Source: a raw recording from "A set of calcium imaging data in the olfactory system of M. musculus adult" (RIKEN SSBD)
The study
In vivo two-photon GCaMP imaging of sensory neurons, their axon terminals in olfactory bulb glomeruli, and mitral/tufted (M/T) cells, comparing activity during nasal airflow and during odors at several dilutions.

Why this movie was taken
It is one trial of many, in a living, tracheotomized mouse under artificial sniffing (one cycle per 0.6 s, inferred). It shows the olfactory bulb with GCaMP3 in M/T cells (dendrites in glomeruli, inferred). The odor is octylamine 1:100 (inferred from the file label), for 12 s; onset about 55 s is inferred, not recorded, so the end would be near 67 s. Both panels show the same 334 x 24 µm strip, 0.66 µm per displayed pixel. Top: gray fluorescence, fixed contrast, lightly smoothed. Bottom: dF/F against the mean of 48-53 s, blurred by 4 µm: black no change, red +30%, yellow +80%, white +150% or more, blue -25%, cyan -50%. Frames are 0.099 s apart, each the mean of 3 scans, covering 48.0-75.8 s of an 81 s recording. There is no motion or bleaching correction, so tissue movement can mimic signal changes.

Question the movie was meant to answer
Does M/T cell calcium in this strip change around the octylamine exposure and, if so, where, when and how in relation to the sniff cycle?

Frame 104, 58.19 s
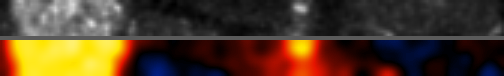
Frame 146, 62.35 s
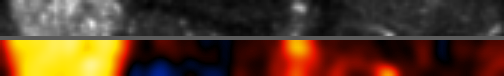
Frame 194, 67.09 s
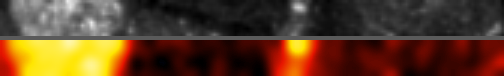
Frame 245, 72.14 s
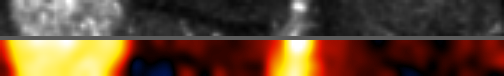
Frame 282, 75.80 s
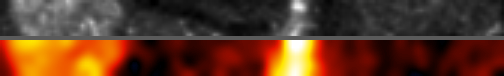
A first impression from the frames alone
Glomerular output switches from sniff-pulsed to tonic at inferred odor end and stays doubled for about 5 s. Seen: until about 67 s dF/F cycles between roughly 85 and 130% every 0.6 s. In the kymograph the deep troughs stop after about 67.7 s, while the signal stays near 93-120% until about 72.5 s. The dimmer territory keeps its 0.6 s swing, so ventilation has probably not stopped. GCaMP3 saturation is a poor explanation, because the same mean level carried large swings during the odor. Indicator decay (half-time about 0.13 s from earlier notes) is too fast to hold the signal for 5 s. Inference: sensory or M/T drive persists without being gated by inhalation, through octylamine retained in mucus, prolonged transduction or release, or persistent M/T firing. The notes report the same persistence and change of mode in repeat trials.

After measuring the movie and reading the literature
Smell signal outlasts odor; its sniff pulses shrink
In four of four trials in one spot of a mouse's olfactory bulb, the signal to a strong amine odor stayed high for seconds after the odor was thought to end, while its big sniff-by-sniff pulses shrank to about the small size seen before the odor.

What cannot be tested comes first: no odor valve, PID or airflow trace exists, sensory input was not imaged, and all four trials show one field with one odor at one dilution. Odor end near 67 s is inferred.

Mitral and tufted cell dendrites in a glomerulus usually brighten with each inhalation of odor. Here, in a tracheotomized mouse on artificial sniffing, the left glomerulus does so strongly during octylamine, with a fitted 0.6 s amplitude of 32-34% of resting fluorescence. At 69.4-72.4 s that amplitude is only 5-8% in four of four trials, while the mean stays at or above its late-odor level. The pulses fade over about 2-4 s rather than switching off, and the signal is still more than doubled when the excerpt ends.

Two results narrow the first reading. The residual rhythm exceeds an off-frequency null in four of four trials and is close to, or larger than, the small rhythm before odor. The output is therefore not purely tonic: the odor-sized pulse is lost. A one-cycle dip near 67 s is clear in two of four trials, marginal in one and absent in one, so it is no longer part of the claim.

The recording is unlikely to have produced this. The same frame averaging resolves large pulses earlier and the neighbouring rhythm later. Every smoothed pixel shows the fall in four of four trials, which argues against cancellation between dendrites. Odor cycles at matched brightness swing at least 63%, against at most 20-32% late, although only one or two matched cycles exist in three trials. Movement is small except for about 2 px in one trial.

The right territory keeps its 0.6 s rhythm in four of four, so ventilation probably continues. Its phase moves after offset, partly from drift in the assumed period, so a changed airflow waveform cannot be excluded.

The cause is inference. Octylamine held in mucus, or prolonged sensory transduction, could hold input high while clean inhalations add little. Passive leftovers do not explain why a small second glomerulus nearly doubles after offset and the right territory rises, both four of four. Release from adaptation or inhibition is possible but unmeasured. Slow odor washout from tubing is the main technical rival.

The nearest paper opened (PMC8059884) reports tonic, breath-uncoupled glutamate signals and slow decay after odor on the same dendrites; PMC13066794 reports long post-odor glomerular activity. What remains as possibly new is loss of odor-sized pulses in one glomerulus at offset, under controlled sniffing. The source paper and two likely precedents could not be read, so I call it a new case of a known kind. Terminal imaging with PID and airflow would decide.

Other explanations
1. Odor still reaching the nose from sticky tubing, about 20%. For: no PID, gradual fade. Against: inhaled residual odor should still pulse strongly; the right territory steps up near 67 s. Needs PID; cannot be run.

2. Persistent M/T firing or offset disinhibition as sole cause, about 15%. For: rises in G2 and right territory, 4 of 4. Against: nothing decisive. Needs imaging of sensory terminals; cannot be run.

3. Changed sniff airflow at 67 s, about 3%. Against: right rhythm persists in 4 of 4. For: it peaks earlier after offset by 27, 48, 29 and 62 degrees. Much of this may be slow drift from a slightly wrong assumed period, since shifts of 30, 30, 28 and 11 degrees also occur from baseline to odor. Trial 29's right rhythm is also weak at 67-69.5 s. Needs airflow; cannot be run.

4. Saturation, slow calcium clearance or motion, about 2%. Against: odor cycles at matched mean swing 63% or more, late cycles at most 20-32% (9, 1, 2 and 2 matched cycles, so thin in three trials); early peak brighter; shifts small except about 2 px in trial 28. Slow clearance cannot raise the signal above late odor.

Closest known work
Nearest opened: PMC8059884 (Moran et al. 2021; passages read). Same: mouse M/T glomerular dendrites; inhalation-linked or tonic glutamate signals; prolonged increases that return slowly after offset; coupling can differ between odors in one glomerulus. Different: glutamate sensor; passages read do not describe one glomerulus losing its large pulses at the offset of one odor. That is what is left as possibly new.

PMC13066794 (iScience 2026; passages read). Same: M/T glomerular calcium, post-odor activity for many seconds, offset checked by PID. Different: awake, 5 s odors, ON and OFF ensembles nearly exclusive, whereas G1 is high in both.

PMC3761593 (Patterson 2013, odor afterimage; tried, not open) and Matsumoto 2009 (persistent mitral discharge; not opened): titles only, from the PMC8059884 reference list. Either may already contain this.

PMC7378796 (passages read): OSN and M/T sniff locking; no offset match.

PMC3610170 (passages read): apparent offset responses from sniff bursts; here sniffing is artificial.

PMC5719977: no match for offset terms.

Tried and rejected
- One-cycle dip as a general feature: narrowed, clear in 2 of 4.
- Complete loss of rhythm: rejected, residual above the off-frequency null in 4 of 4.
- Out-of-phase dendrites cancelling in the ROI average: rejected, every smoothed pixel falls in 4 of 4 and late coherence is 0.83-0.94. Finer-scale cancellation is not excluded.
- Three-scan averaging or excerpting: averaging is fixed at 0.099 s, about six frames per sniff, and the same frames resolve large pulses before 67 s and the right rhythm after it. The excerpt ends at 75.8 s, so full decay is unseen.
- Duplicate frames: none.
- Bright neurite as an odor-off marker: rejected, it falls from about 63-64 s.
- Right-territory phase shift as evidence of changed flow: undecided because of period drift.
- Two searches were refused after ten, so depolarization block and persistent discharge were not searched properly.

